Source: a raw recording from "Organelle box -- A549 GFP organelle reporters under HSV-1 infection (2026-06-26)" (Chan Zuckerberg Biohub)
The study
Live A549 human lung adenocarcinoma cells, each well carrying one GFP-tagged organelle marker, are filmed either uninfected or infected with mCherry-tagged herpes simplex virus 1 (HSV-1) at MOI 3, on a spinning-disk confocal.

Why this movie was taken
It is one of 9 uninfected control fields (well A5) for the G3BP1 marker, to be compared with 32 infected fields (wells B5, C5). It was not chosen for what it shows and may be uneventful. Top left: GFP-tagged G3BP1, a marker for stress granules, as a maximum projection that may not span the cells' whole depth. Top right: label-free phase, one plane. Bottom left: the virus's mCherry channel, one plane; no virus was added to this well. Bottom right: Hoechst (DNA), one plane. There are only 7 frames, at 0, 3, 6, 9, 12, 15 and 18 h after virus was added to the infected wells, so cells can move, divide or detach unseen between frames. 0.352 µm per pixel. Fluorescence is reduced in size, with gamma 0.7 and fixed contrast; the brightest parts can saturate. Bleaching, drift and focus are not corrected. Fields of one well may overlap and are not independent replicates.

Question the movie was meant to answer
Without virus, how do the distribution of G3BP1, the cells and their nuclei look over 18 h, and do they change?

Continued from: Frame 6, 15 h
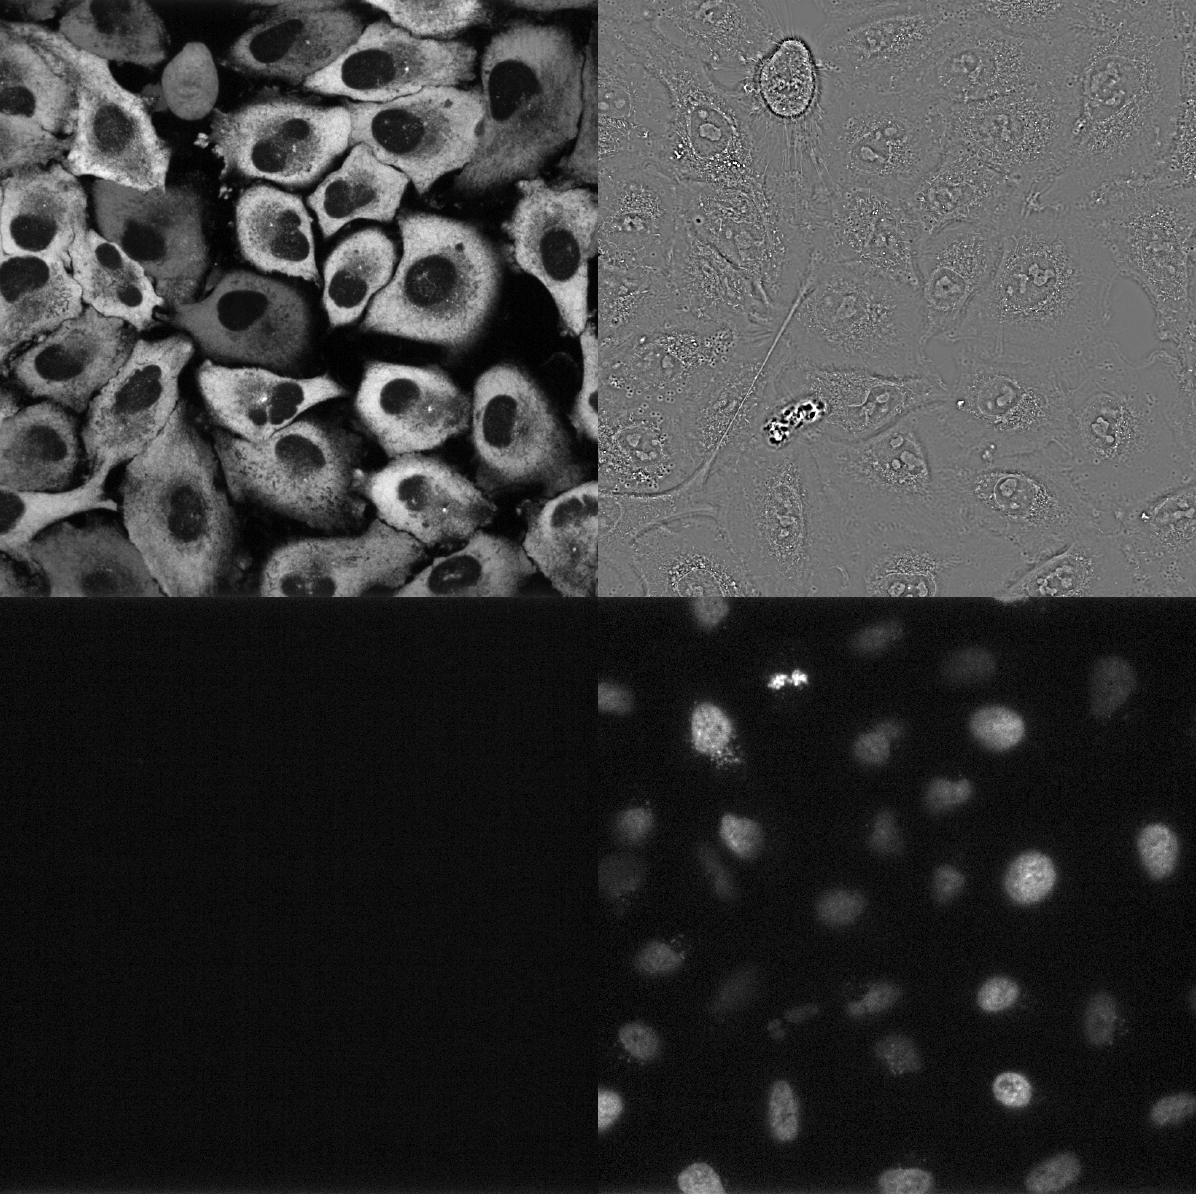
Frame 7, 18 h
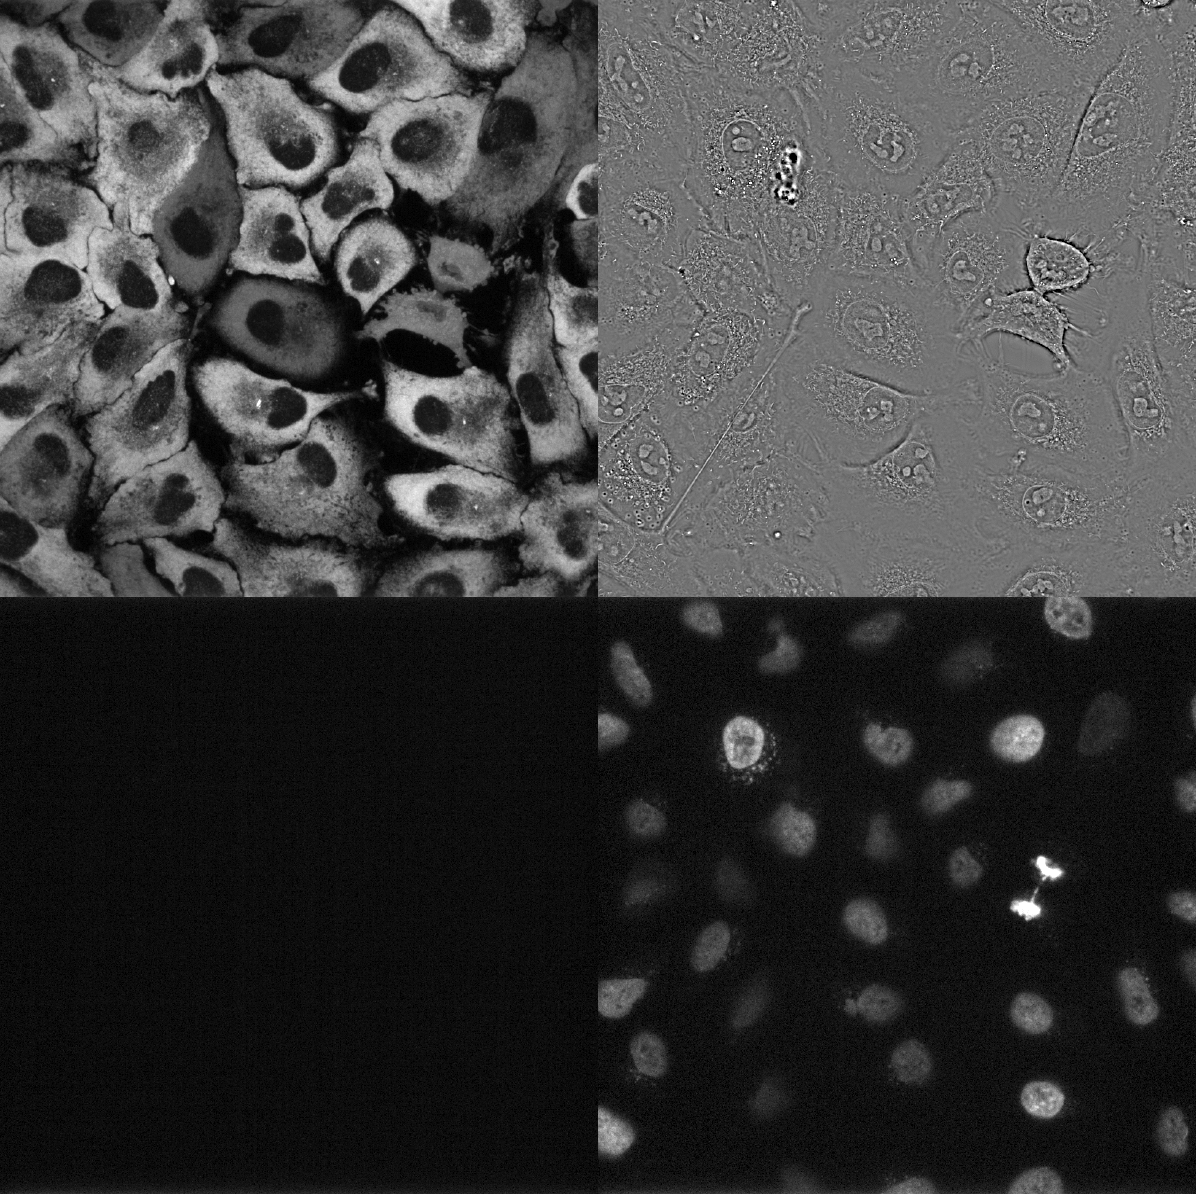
The large cell with the big, bright nucleus has apparently divided, with an error. Two small cells replace it, re-spreading with spiky edges. Their compact, intensely Hoechst-stained chromatin masses hold together about as much signal as the single nucleus did at 15 h, and a thin DNA thread joins them: late mitosis with a chromatin bridge. In other work such bridges give rise to micronuclei and nuclear buds (PMC2851613), so this is a plausible source of the lobed nuclei and micronuclei seen earlier, though not proof of their origin.

The rounded cell at the upper edge has been replaced by spread cells, one with an irregular nucleus and a small fragment beside it. This favours mitotic exit over apoptosis, with lineage inferred. The refractile dead-cell remnant has moved on across the monolayer, and the cells beneath it remain spread.

Neighbours have filled much of the open space. Several central cells keep their juxtanuclear G3BP1 focus, including the one with the multilobed nucleus, so some foci last for hours; the new daughters show none. G3BP1 otherwise remains diffuse and mCherry dark: uninfected cells migrated and divided, often imperfectly, without a visible widespread stress-granule response.

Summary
In these A549 cells, GFP-G3BP1 reports whether mRNA-binding protein stays dispersed or condenses into stress granules, as it does in other work when translation initiation stalls. Here it stayed mostly diffuse, cytoplasmic and excluded from interphase nuclei for 18 h. Meanwhile the cells moved and proliferated. A dim cell apparently gave two dim sisters by 3 h, still recognisable at 18 h. Four compact daughters with lobed, strongly stained nuclei appeared at 6 h; the three that can be followed had spread, with rounder, less condensed nuclei, by 9 h, when six angular daughters of three other cells appeared. Rounded cells at 6, 9, 12 and 15 h fit mitosis, though some fates are uncertain. At 18 h two re-spreading daughters shared a chromatin bridge, replacing a large cell present at 15 h. From 9 h a DNA-containing, G3BP1-free remnant, probably of a dead cell, drifted over the monolayer. Visible nuclei rose from about 22 to about 40, including those cut by the field edge; division, migration and focus all affect that count. By the end, cells had filled most of the open space.

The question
The movie answers this clearly for stress granules in this field, and partly for cell fate. All seven frames show diffuse cytoplasmic G3BP1, and no cell visibly fills with scattered granules; an infected field shown at the same contrast does have such cells at 6 h, so they would have been seen here. A few juxtanuclear foci form the baseline, from 0 h to 18 h, and occur in another field of this well; infected cells should be judged against them. Nuclei change chiefly through apparent division and later decondensation and rounding (6 and 9 h); many are lobed or fragmented even without virus. Density increases, so time alone alters the culture, but part of the jump in G3BP1-covered area between 3 and 6 h, shared by other fields of the well, probably reflects thin margins registering better. Three-hour gaps hide short-lived granules and most lineages. mCherry remained dark. This is one field, so it cannot establish how variable the well is.

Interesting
1. Some cells keep one or a few juxtanuclear G3BP1 foci (0–18 h). One was seen at every time point, through its cell's apparent division at 9 h; the large cell's foci weakened by 15 h, before its own. They could be small condensates, centrosome-associated material or aggregates of overexpressed protein. Their presence is fairly certain, their identity unknown. Poly(A) RNA, eIF3 and γ-tubulin staining, cycloheximide, FRAP and endogenously tagged G3BP1 would discriminate.

2. Mitosis is error-prone: the 18 h bridge is convincing, and lobed or fragmented nuclei follow several inferred divisions. The bridge could produce such nuclei, but that link is uncertain. Hoechst with illumination might contribute; a related dye, SiR-Hoechst, causes anaphase bridges under light (PMC10509460). Imaging every 2–5 minutes with H2B and lamin markers, with and without Hoechst and at different light doses, would test it.

3. Fine Hoechst-stained puncta surround some nuclei, notably in one persistent upper cell in all frames, clearest from 3 h, where they lie in a zone of phase-dense granules. They might be dye in lysosomes, mitochondrial DNA or mycoplasma. The puncta are clear, the cause is not. LysoTracker, TFAM staining and mycoplasma PCR would separate these.

